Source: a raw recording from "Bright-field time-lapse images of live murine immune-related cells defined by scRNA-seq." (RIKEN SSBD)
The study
The depositors filmed single live mouse cells in bright field, then isolated each with an automated cell picker and profiled it by single-cell RNA sequencing, which gave its type. One set covers three cell lines (T cell, leukemia, hematopoietic progenitor); the other covers primary blood CD4+ T, CD8+ T and B cells.

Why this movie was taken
It is one of many recordings pairing a cell's appearance with its sequencing-defined type, and was not chosen for any event. This cell was typed as leukemia line; the three lines were imaged as a mixture (inferred from the file name). Greyscale transmitted light, Nikon Ti2-E inverted microscope, 20x objective, one focal plane. Brightness is optical contrast and depends on focus; there is no reporter. 30 frames, 1 min apart, 0 to 29 min. The field is a 32 x 32 µm crop, 0.08 µm per pixel after 4x bicubic enlargement from 100 x 100 px, with one fixed contrast and no averaging. The crop appears re-centred on the cell in each frame (inferred), so travel across the dish cannot be read. No treatment or control is recorded; medium, temperature and substrate are unknown.

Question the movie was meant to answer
What do the outline, internal texture and surface of this cell look like over 29 min, and do they change?

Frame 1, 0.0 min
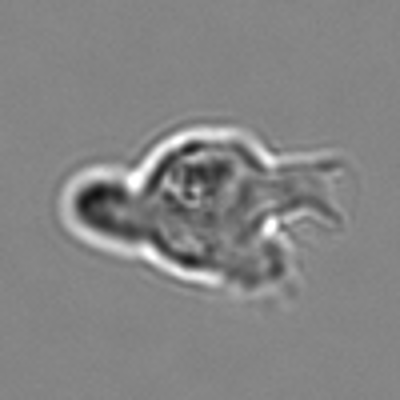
The subject is a single mouse leukemia-line cell, a blood-lineage cell that is soft, largely filled by its nucleus and bounded by a thin actomyosin cortex. In related leukocytes, actin polymerisation pushes out thin sheets at the front, while myosin II contracts the cortex and gathers the rear into a rounded uropod; where the cortex weakens or detaches, pressure can instead swell out a smooth bleb. With no stimulus recorded, the movie probes how the cell's spontaneous shape and texture change over half an hour, later tied to its transcriptional identity.

The cell starts out strongly polarised rather than round. Its body tapers through a neck into a thick, smooth, blunt lobe, while the opposite side spreads into a thin, low-contrast sheet with ridged edges and a second, ragged protrusion beside it, separated by a concave notch. The thin side is probably an actin-rich lamella gripping the substrate, and the lobe a uropod, although a large bleb or blunt leading pseudopod would look similar. Mottled texture in the body probably comes from organelles, vesicles and the nucleus, which cannot be told apart without a label. The continuous outline and structured interior suggest an intact cell, and one frame cannot give its direction of movement.

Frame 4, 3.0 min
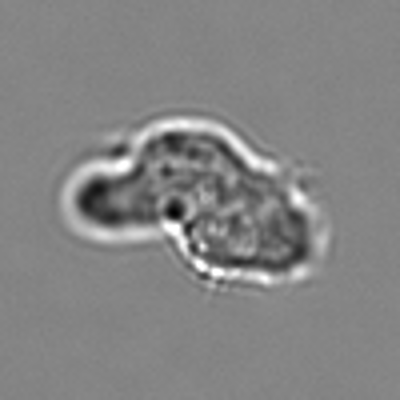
The cell is remodelling its body minute by minute while holding one pole almost fixed. Within the first minute the thin sheet disappears and the body instead carries a blunt knob and a tapering arm on opposite flanks. By 2 min these give way to a rounded hump and a thick arm opposite the lobe, and by 3 min the body is more compact, with a broad rounded end. Protrusions several micrometres long thus form and vanish within about a minute, probably by competing actin-driven extension and myosin-driven contraction, with some pressure-driven bulging possible.

The smooth lobe outlasts them all, which makes a transient bleb unlikely. Measured against the faint background of the dish, it also stays within about 1.5 µm of one spot, so it is probably where the cell is held: a uropod-like rear that remains attached would fit. Dark, round, vesicle-like spots near the neck change position, but may not be the same structure each minute. Fine beading on the body's edge beside the neck at 3 min is probably membrane folds or small blebs left by local contraction.

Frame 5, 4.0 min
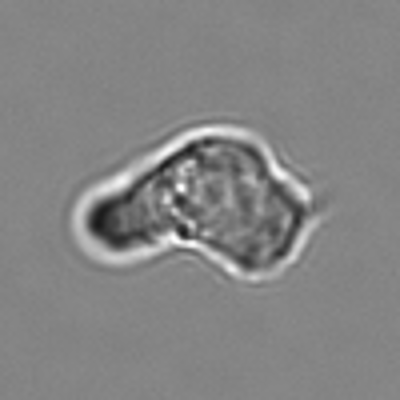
The cell is smoothing its constriction into a taper, so that the lobe and body now form one continuous wedge. The notch between lobe and hump on one flank has straightened within a minute, while the opposite notch persists but is shallower. Probably cortical tension redistributed and cytoplasm filled the neck; a fixed ring of contraction would have kept both sides pinched. The beading beside the neck is gone, which suits transient folds or tiny blebs that were drawn flat or resorbed.

Bright and dark granules now cluster across the junction of lobe and body, with a more evenly textured region beyond them. That region may be the nucleus, with organelles packed behind it, as in other migrating leukocytes where they sit between nucleus and uropod. A small focus shift could also have brought the granules into view. The far end has become angular, with a faint pointed extension, perhaps a small actin-rich protrusion or a retraction remnant. The blunt lobe remains, so polarity is retained.

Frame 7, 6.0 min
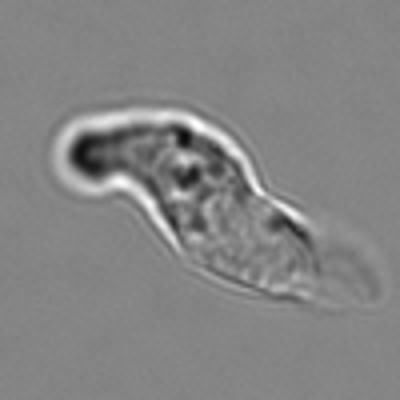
The cell has gone through a shortening and re-extension in two minutes, ending with a broad thin sheet opposite the persistent lobe. At 5 min the body is compact and the lobe sits as a short, rounded knob behind a renewed constriction, so the smoothing at 4 min was brief; faint ragged folds already project from the far side. By 6 min the cell is a bent column about 27 µm long including its sheet, the lobe is drawn out on a thick neck, and the folds have given way to a smooth-edged, nearly organelle-free sheet several micrometres wide.

Myosin contraction probably shortened the cell before actin polymerisation spread the sheet. On the dish the lobe shifts only about 1 µm from 5 to 6 min while the centre of the cell moves about 6 µm away from it and swings round by roughly 35°. The cell is thus extending from a held pole, which suits a lamella pulling against an attached, uropod-like rear.

Coarse granules spread through the body and along its edge at 5 min, then mostly lie nearer the lobe at 6 min, so organelles may shift with the deformation, although focus could contribute. The nucleus remains unidentified.

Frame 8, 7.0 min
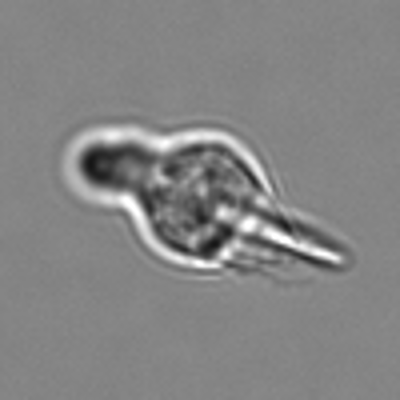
The cell has pulled its body back into a ball about 10 µm wide and gathered its broad sheet into a narrow, stiff-looking projection. The bent column of 6 min is gone, the neck is notched on both sides again, and the lobe is a shorter, thick knob. Cortical myosin contraction probably rounded the body, as at 5 min, but this time the opposite pole stays extended.

That projection is straight and roughly 9 µm long, with faint folds and a scalloped membrane edge beside it. The sheet therefore probably folded or lifted into a ridge, leaving some membrane still spread. A new actin-bundled protrusion, or an arm held taut by adhesion at its tip, would look similar.

Coarse granules no longer cluster beside the neck; the body is mottled throughout, with a dark patch at the projection's base. This weakens the proposed nucleus-ahead-of-organelles arrangement, though rounding and focus also alter texture. The lobe keeps its pole through this second shortening.

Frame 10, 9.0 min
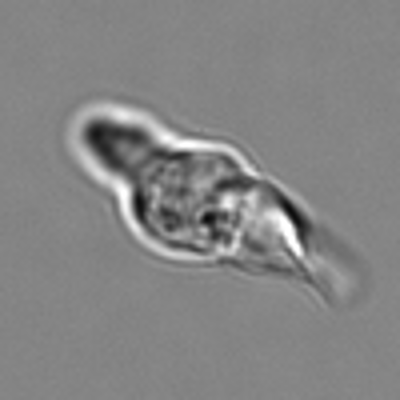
The cell is reworking its folded front: thick cytoplasm first reaches into the protrusion's base, then lies further back, leaving a thin sheet extended. By 8 min the straight ridge has bent into a curved fold along one flank of a teardrop-shaped body, with a short, faint flap at its tip. By 9 min the body is compact again, bounded by a ragged edge, and a folded sheet reaches well beyond it.

The same kind of curved fold runs along the sheet's flank at 9 min, favouring a folded lamella at 7 min over a stiff actin-bundled spike or an arm held taut at its tip. Actin probably keeps the sheet extended while cortical contraction pulls the thicker cytoplasm back, although the sheet merely lying over or beside the body at 8 min would look similar. The flap's blurred end may be lifted off the substrate.

Dark granules at 9 min gather at the body-sheet boundary, away from the lobe, so the earlier nucleus-ahead-of-organelles proposal has little support, although focus could contribute. The lobe becomes more conical but keeps its pole, so polarity outlasts these shape changes.

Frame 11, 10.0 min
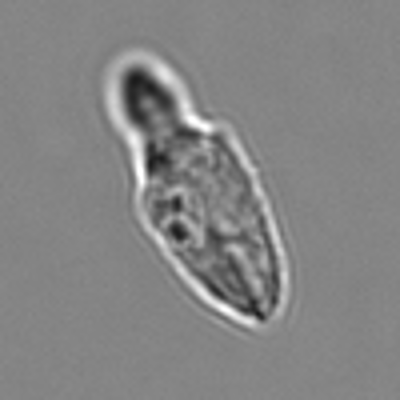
The cell has swung round its lobe and drawn its folded sheet and compact body into one smooth, tapered shape within a minute. It turns by about 30° on the dish: its centre moves nearly 5 µm while the lobe shifts only about 0.5 µm, so the lobe is the pivot and probably an attachment point. The body now reaches almost to the far tip, and the whole cell is slightly shorter than when the sheet was outstretched, at about 24 µm.

Cytoplasm may have flowed forward into the sheet as it was carried round. The filled front does not lie where the sheet lay a minute ago, however, so withdrawal of that sheet and extension in a new direction would fit equally well. Creases converging on the tip are probably leftover membrane folds, though actin bundles are possible. The neck is sharply notched on one flank only, which again argues against an even contractile ring and suits a neck bent by the swing.

Two dark, bright-rimmed spots, about 1 µm across, now lie along one flank. They are probably vesicles or dense granules, but cannot be matched securely to those at 9 min.

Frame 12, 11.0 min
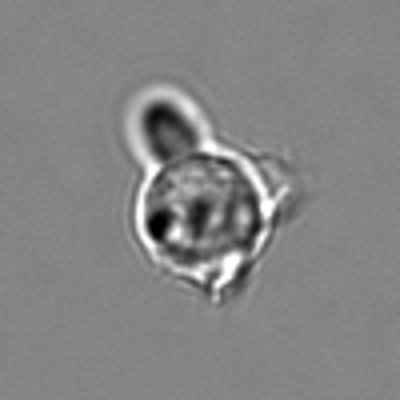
The cell has collapsed its tapered body into a ball about 10 µm wide, shortening from roughly 24 to 17 µm within a minute. The lobe stays at the same place on the dish, within about 0.3 µm, while the body is drawn back toward it. Cortical myosin contraction, with release of whatever grip the far tip had, probably pulled the thick cytoplasm back to the held pole. It left little membrane skirts behind: a creased remnant opposite the lobe and a thin flap with a sharp rib on the neighbouring flank. These are probably folded lamella, though the flank flap could be newly extended by actin.

The neck is now notched on both sides and a curved boundary crosses the lobe's base, so a temporary ring-like constriction is again possible, contrary to the emphasis at 10 min. A tense round body meeting a raised lobe would look similar; the lobe's broad, soft halo suggests that it sits out of focus.

The dark spot by the flank is larger, about 2 µm, perhaps through vesicles crowding together as the body rounded, or through focus; fusion cannot be shown.

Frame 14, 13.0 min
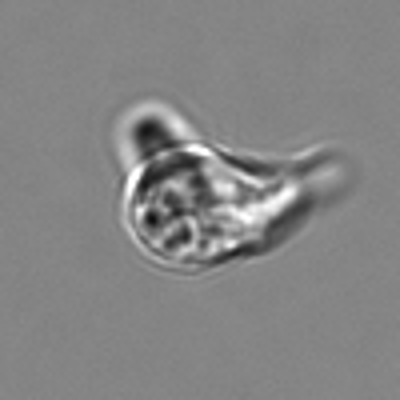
The cell has moved its leading protrusion from the pole opposite the lobe to the flank. By 12 min the creased remnant has smoothed into a low, bright-edged fold that wraps the body from the far end to the flank, with a thin, blurred flap beyond it. By 13 min a broad, ridged sheet reaches about 9 µm from that flank, roughly at right angles to the lobe, and the far-end fold has gone. The flank flap at 11 min may thus have been the start of a new front rather than leftover lamella. Actin assembly probably drove the extension, with cytoplasm filling its base; the blurred tip is probably raised or very thin.

The lobe's neck opens at 12 min, then the body's edge crosses its base again at 13 min while the lobe looks shorter. Since the lobe itself has not moved on the dish, this favours a lobe partly overlapped by the body over a lasting contractile ring, though true shortening is possible.

The large dark spot has given way to smaller spots, mostly in the rounded body away from the sheet, so crowding or focus explains it better than fusion.

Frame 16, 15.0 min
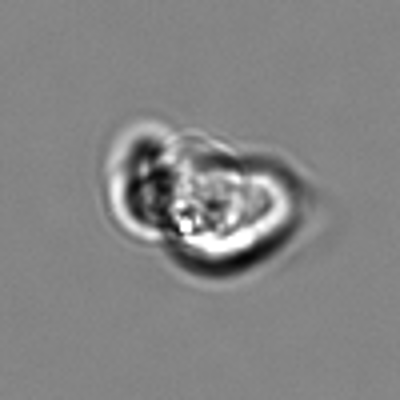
The cell is committing its bulk to the new flank front, drawing its body close against the lobe until it pinches into two unequal parts. By 14 min cytoplasm has filled the sheet into a thick, ragged-ended arm, and the lobe opens broadly into the body, again arguing against a lasting contractile ring. By 15 min the front is a blunt, smooth wedge with only a faint fringe, and the cell spans about 16 µm, much as it did a minute earlier. Actin-driven extension probably gave way to cortical contraction, with cytoplasm squeezed forward.

The rounded body end beside the lobe has been drawn in by a few micrometres, so lobe and body end now form one dark, bean-shaped rear, and a new notch cuts the opposite flank. The lobe is only partly hidden: its rounded tip lies at the same spot on the dish as at 13 and 14 min, so the rear keeps its place while the body is pulled against it. Opposite edge contrast suggests that front and rear lie at different heights, so tilting or overlap could exaggerate the pinch; nothing here shows division.

One dark granule holds its place to 14 min, but bright spots beside the new junction at 15 min may reflect focus.

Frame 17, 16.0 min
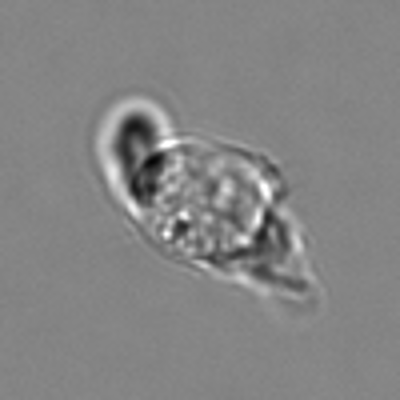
The cell has straightened and spread again within a minute, lengthening from about 16 to 22 µm and recovering its lobe-to-sheet axis. The lobe stands out once more as a smooth knob, and a tapered, creased sheet extends about 7 µm beyond the rounded body on the opposite side. The lobe has hardly moved on the dish, so the body must have been drawn over or against it at 15 min and has now moved away.

The deep notch has opened into one continuous flank, so the pinch was a transient bend or contraction. The heavy edge contrast has also faded, suggesting that the body flattened or settled nearer the focal plane. Relaxed cortical tension and actin-driven spreading probably acted together, and small ridges on the body's shoulder are probably leftover membrane folds.

A dark granule with bright neighbours keeps roughly its place near one flank, so those spots are probably real vesicles or dense granules rather than only a focus effect.

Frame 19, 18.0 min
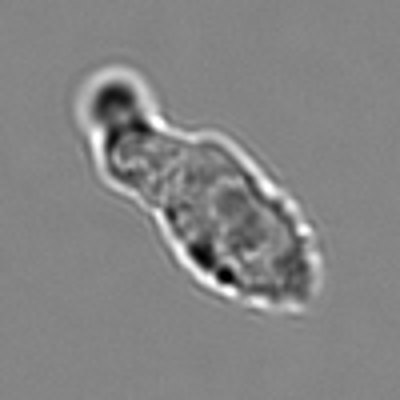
The cell has filled its front sheet with cytoplasm and stretched into a smooth spear about 27 µm long by 17 min, as long as its extension with the thin sheet at 6 min, then drawn back its pointed tip to about 24 µm by 18 min. The rounded body edge and the creases seen at 16 min vanish as the sheet fills, so actin-led spreading was probably followed by forward cytoplasmic flow. The retracted end is blunt with a beaded edge, probably surplus membrane gathered into folds or tiny blebs by cortical contraction, or the start of a new ruffling front.

A shallow waist now separates a narrower rear segment from the front body, while the lobe still keeps its pole. Inside the front body, an oval, pale-rimmed area with darker patches may be the nucleus, with finer-grained cytoplasm behind it. That partly revives the nucleus-ahead arrangement, but two dense granules lie beside the oval against the flank, so organelles are not strictly sorted behind it. Focus could sharpen these features.

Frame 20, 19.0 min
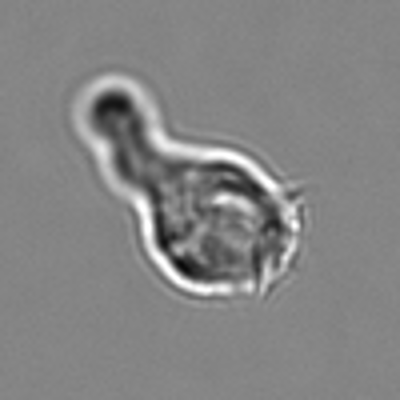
The cell is emptying its narrow rear segment and gathering its bulk into a rounded body, shortening from about 24 to 22 µm. The segment behind the 18 min waist has slimmed from roughly 7 to 5 µm and now forms, with the lobe, one smooth stalk on a body about 11 µm wide. Cortical contraction at the rear probably squeezed cytoplasm forward while the far end pulled back. The stalk's broad, soft halo suggests that it is lifted off the focal plane, so tilting could add to its slimness.

At the far end, the beaded edge has become a narrow creased rim with pointed folds. It has not advanced, which favours surplus membrane or lamella remnants over a growing front, though small ruffles remain possible.

Strong curved bands now edge part of the interior, perhaps the nuclear margin or an overlying fold, so the nucleus is still unconfirmed. The two dense granules have given way to one elongated dark patch on the same flank, probably through crowding or focus.

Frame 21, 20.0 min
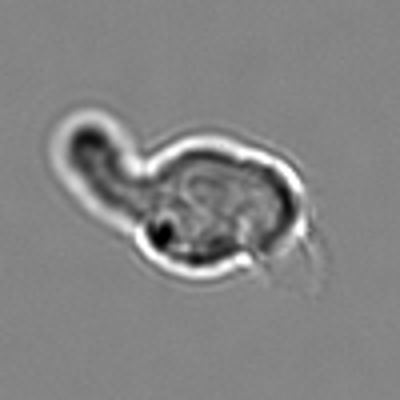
The cell is extending a thin sheet from its far end again while its body swings about the lobe and bends sharply on its stalk. The body turns by about 20° on the dish and its centre moves about 4 µm, whereas the lobe shifts only about 1 µm. Where the creased rim sat at 19 min, the thick body edge now opens onto a faint membrane with fine ribs reaching about 3-5 µm outward. That advance makes a new actin-driven lamella more likely than the surplus-membrane reading I favoured at 19 min, although unfolding of stored membrane could contribute.

The body has lengthened to about 13 µm, and its neck is sharply notched on one flank only. Uneven cortical contraction, or a front gripping and pulling to one side, probably bent the stalk against its fixed end. The lobe keeps its pole.

The strong curved bands inside have faded to a weak swirl, so an overlying fold or focus explains them better than a nuclear margin. A very dark, roughly 2 µm patch now lies beside the neck, perhaps granules crowded there by the bend, with darker material trailing along the same flank.

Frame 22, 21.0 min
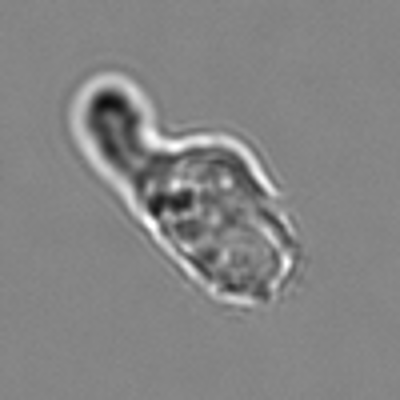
The cell is filling its new front and swinging its body back into line with the stalk. It turns by about 18° on the dish, undoing most of the previous minute's swing, while the lobe barely moves. The thin ribbed membrane of 20 min has given way to a broad, angular, mottled end at the same part of the body, so cytoplasm probably flowed into the sheet as it was carried round, although withdrawal of that sheet and a fresh extension would look similar. A step along one flank, where the heavy body edge passes into a fainter contour, suggests that this front segment is flatter than the body behind it.

The flank that bulged beside the neck is now almost straight, and the opposite notch is shallower. The bend was therefore a brief distortion about the fixed lobe, relieved by cortical relaxation, forward flow or a change in the front's grip. The stalk remains thick, soft-haloed and at its usual pole.

The very dark patch beside the neck now appears as two adjoining dark bodies with bright spots nearby, which supports clustered granules or vesicles over one large structure. They lie behind the front again, but no nucleus can be identified, and focus may sharpen this texture.

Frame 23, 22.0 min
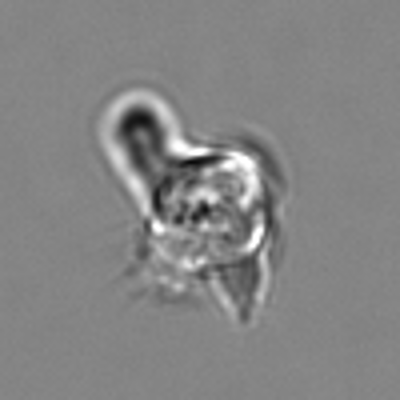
The cell has pulled its thick cytoplasm out of the broad front it filled a minute ago and rounded into a body about 10 µm wide, while thin membrane stays out on several sides. Opposite the stalk, a flat triangular flap about 5 µm long tapers to a point. It lies within the ground the front covered a minute ago, so it is probably what remains of that front, drawn narrow by cortical contraction and perhaps held at its tip by adhesion.

A ragged fringe with fine spokes now fans from the flank that was smooth and nearly straight. On the dish it lies beyond the earlier outline, where no membrane had been, so new actin-driven ruffles or filopodia are more likely than retraction fibres. Strong inner bands along the opposite flank, with a fainter contour outside, suggest a raised body surrounded by a thin skirt.

The lobe keeps its place and size, so contraction acted mainly on the front. The paired dark bodies now appear as several smaller spots nearer the body's centre, further favouring clustered granules, though focus may contribute.

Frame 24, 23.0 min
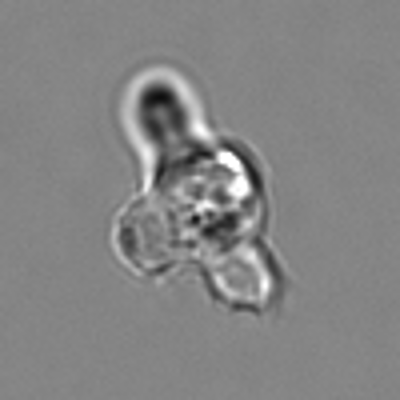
The cell now pushes cytoplasm into two competing fronts, replacing its thin membrane with two blunt lobes within a minute. Where the ragged fringe fanned from the flank, a smooth, round bulge about 6-7 µm wide has spread out and the fine spokes are gone. Its even curve could mean a pressure-driven bleb, with cortical contraction forcing fluid cytoplasm through a weak spot. Its faint rim, much weaker than that of the thick rear lobe, and its origin at an already ruffling edge suit a flat, actin-led pseudopod at least as well; one frame cannot separate them.

The triangular flap has become a blunt-ended arm of similar length, with a mottled interior. It has probably filled too, and loss of its point weakens my 22 min suggestion that adhesion held the tip.

The body between them stays rounded and the rear lobe keeps its pole. Most dark granules remain in the body, with a larger dark patch toward the arm's base, while the bulge is paler apart from one dark patch near its outer edge; focus may exaggerate both.

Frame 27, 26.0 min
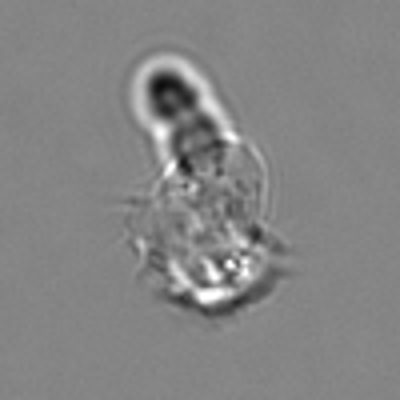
The cell lets both fronts of 23 min collapse, then builds new ones and ends flattened and spiky. By 24 min the flank bulge has shrunk to a low hump, quick enough for a bleb being pulled back in, though a failed pseudopod fits too. The blunt arm has become a round, heavily edged knob, probably swollen and lying at another height. By 25 min the knob is gone, the body is a tapered column, and two pale, granule-poor lobes have spread from its far end and flank. A faint blurred ring beyond may be a raised part of the cell or something floating.

By 26 min these have given way to a low-contrast body about 11 µm wide, fringed with fine spikes on both sides. Its outline covers no more ground than the lobed shape of 25 min, so its weak contrast points to flattening of the body rather than further overall spreading. The spikes could be filopodia or retraction fibres. Bright and dark granules crowd the thicker far edge.

The lobe keeps its pole, but its stalk is now pinched into two beads, probably by uneven cortical contraction or overlap with the body.

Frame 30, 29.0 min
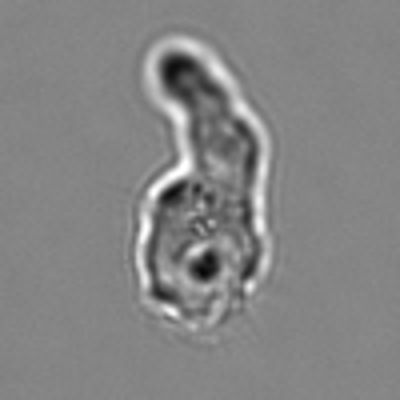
The cell draws in its spiky far edge, rounds up, then lengthens into a thick column about 23 µm long with its lobe still at the same pole. By 27 min the body is a firmer-edged dome, with fine fibres projecting from several sides. Some are probably retraction fibres, but those beside the neck flank were not there a minute earlier and may be new filopodia. By 28 min the flank fibres are gone, a smooth bulge swells beside the neck, and a ragged skirt remains at the far end. By 29 min the bulge has flattened and the skirt has shrunk to a creased rim, probably through cytoplasm redistribution and lamella withdrawal.

The beaded stalk becomes continuous with the body, so the pinch was temporary. A dark, pale-rimmed spot about 2.5 µm across near the far end may be a large vesicle or a membrane fold; focus could exaggerate it.

Across 29 min, outline, surface and texture change every minute, while the uropod-like lobe persists and ends within about 1.5 µm of where it began on the dish. The cell has not crawled away: its body has extended, collapsed and swung round this held pole, ending about 70° from its first direction. It shows no division or lysis, and its nucleus remains unresolved.

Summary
This leukemia-line cell is a soft, polarised cell whose shape probably reflects actin assembly pushing out thin membrane, pressure driving cytoplasm into it, and myosin contracting the cortex. The crop follows the cell, but the faint background texture of the dish shows how it moves: a smooth, blunt lobe stays within about 1-2 µm of one spot for 29 min, while the body extends, collapses and swings around it through about 90°. The cell therefore acts as if tethered by this pole. It repeatedly spread a sheet and pulled back: a sheet at 6 min gave way to a rounded body at 7 min, and a folded sheet at 9 min to a tapered column at 10 min and a ball at 11 min. The front moved to the flank at 13 min. The cell was bent and about 16 µm long at 15 min, with the body drawn against the lobe, and stretched to about 27 µm at 17 min. Fronts competed at 23 min, when a smooth flank bulge could have been a bleb or a flat pseudopod, and the cell was flat and spiky at 26 min before forming a column by 29 min. The lobe is probably a uropod that did not let go, though no label proves it.

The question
The movie answers this clearly for outline and partly for surface and texture. The outline changes every minute, from lobed with a sheet (0 and 9 min), to compact and bent (15 min), to wedge-like (21 min) and columnar (29 min), while one lobe holds its place. The surface alternates between smooth stretches and ragged folds, fringes or spikes (9, 22 and 26 min). The interior stays mottled with shifting granules, but changes in focus and cell height prevent firm reading of the texture; 15 min shows this best. The nucleus is never identified. A few sister recordings show that these features alone do not mark the leukemia line: one other leukemia-line cell and a progenitor-line cell carry a similar knob, another leukemia-line cell ruffles without one, and a further leukemia-line cell and a T-line cell stay mostly round.

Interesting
1. The lobe is a fixed point. It usually moves less than 0.5 µm between frames, while the cell's centre moves up to about 6 µm. In neutrophils that cannot retract the uropod, polarisation and front extension continue, and with myosin light chain kinase inhibited the unretracted rear stays anchored to the substratum (PMC3808352), so a weakly contractile or unusually sticky rear would fit; capture on the dish or on debris would too. In the progenitor-line recording the knob trails a travelling cell, which supports a rear identity. The fixed position is quite certain, its cause is not. Adhesion imaging, non-adhesive coatings and phosphorylated myosin staining would test it.

2. The lobe looks smooth and lacks coarse granules (0, 9, 21 and 29 min), whereas lysosomes gather in the uropod of migrating dendritic cells (PMC8184920). It sits out of focus, so blur may hide granules, or it may be organelle-poor. Uropod markers (CD44, phosphorylated ERM), organelle dyes and a focus stack would decide.

3. The body swings both ways around the lobe, by about 35° at 5-6 min, 30° at 9-10 min, and 20° out and back at 19-21 min. Fronts pulling in new directions against the tether, or passive drift of a loosely held body, could cause this. Sheets are often followed by a filled front (13-14, 16-17 min), suggesting that spreading and filling are coupled; at 9-10 and 20-21 min the filled front lies off the earlier sheet's position, so a separate extension is possible. Filming every few seconds with actin and myosin reporters, then inhibiting Arp2/3 or ROCK, would test both.

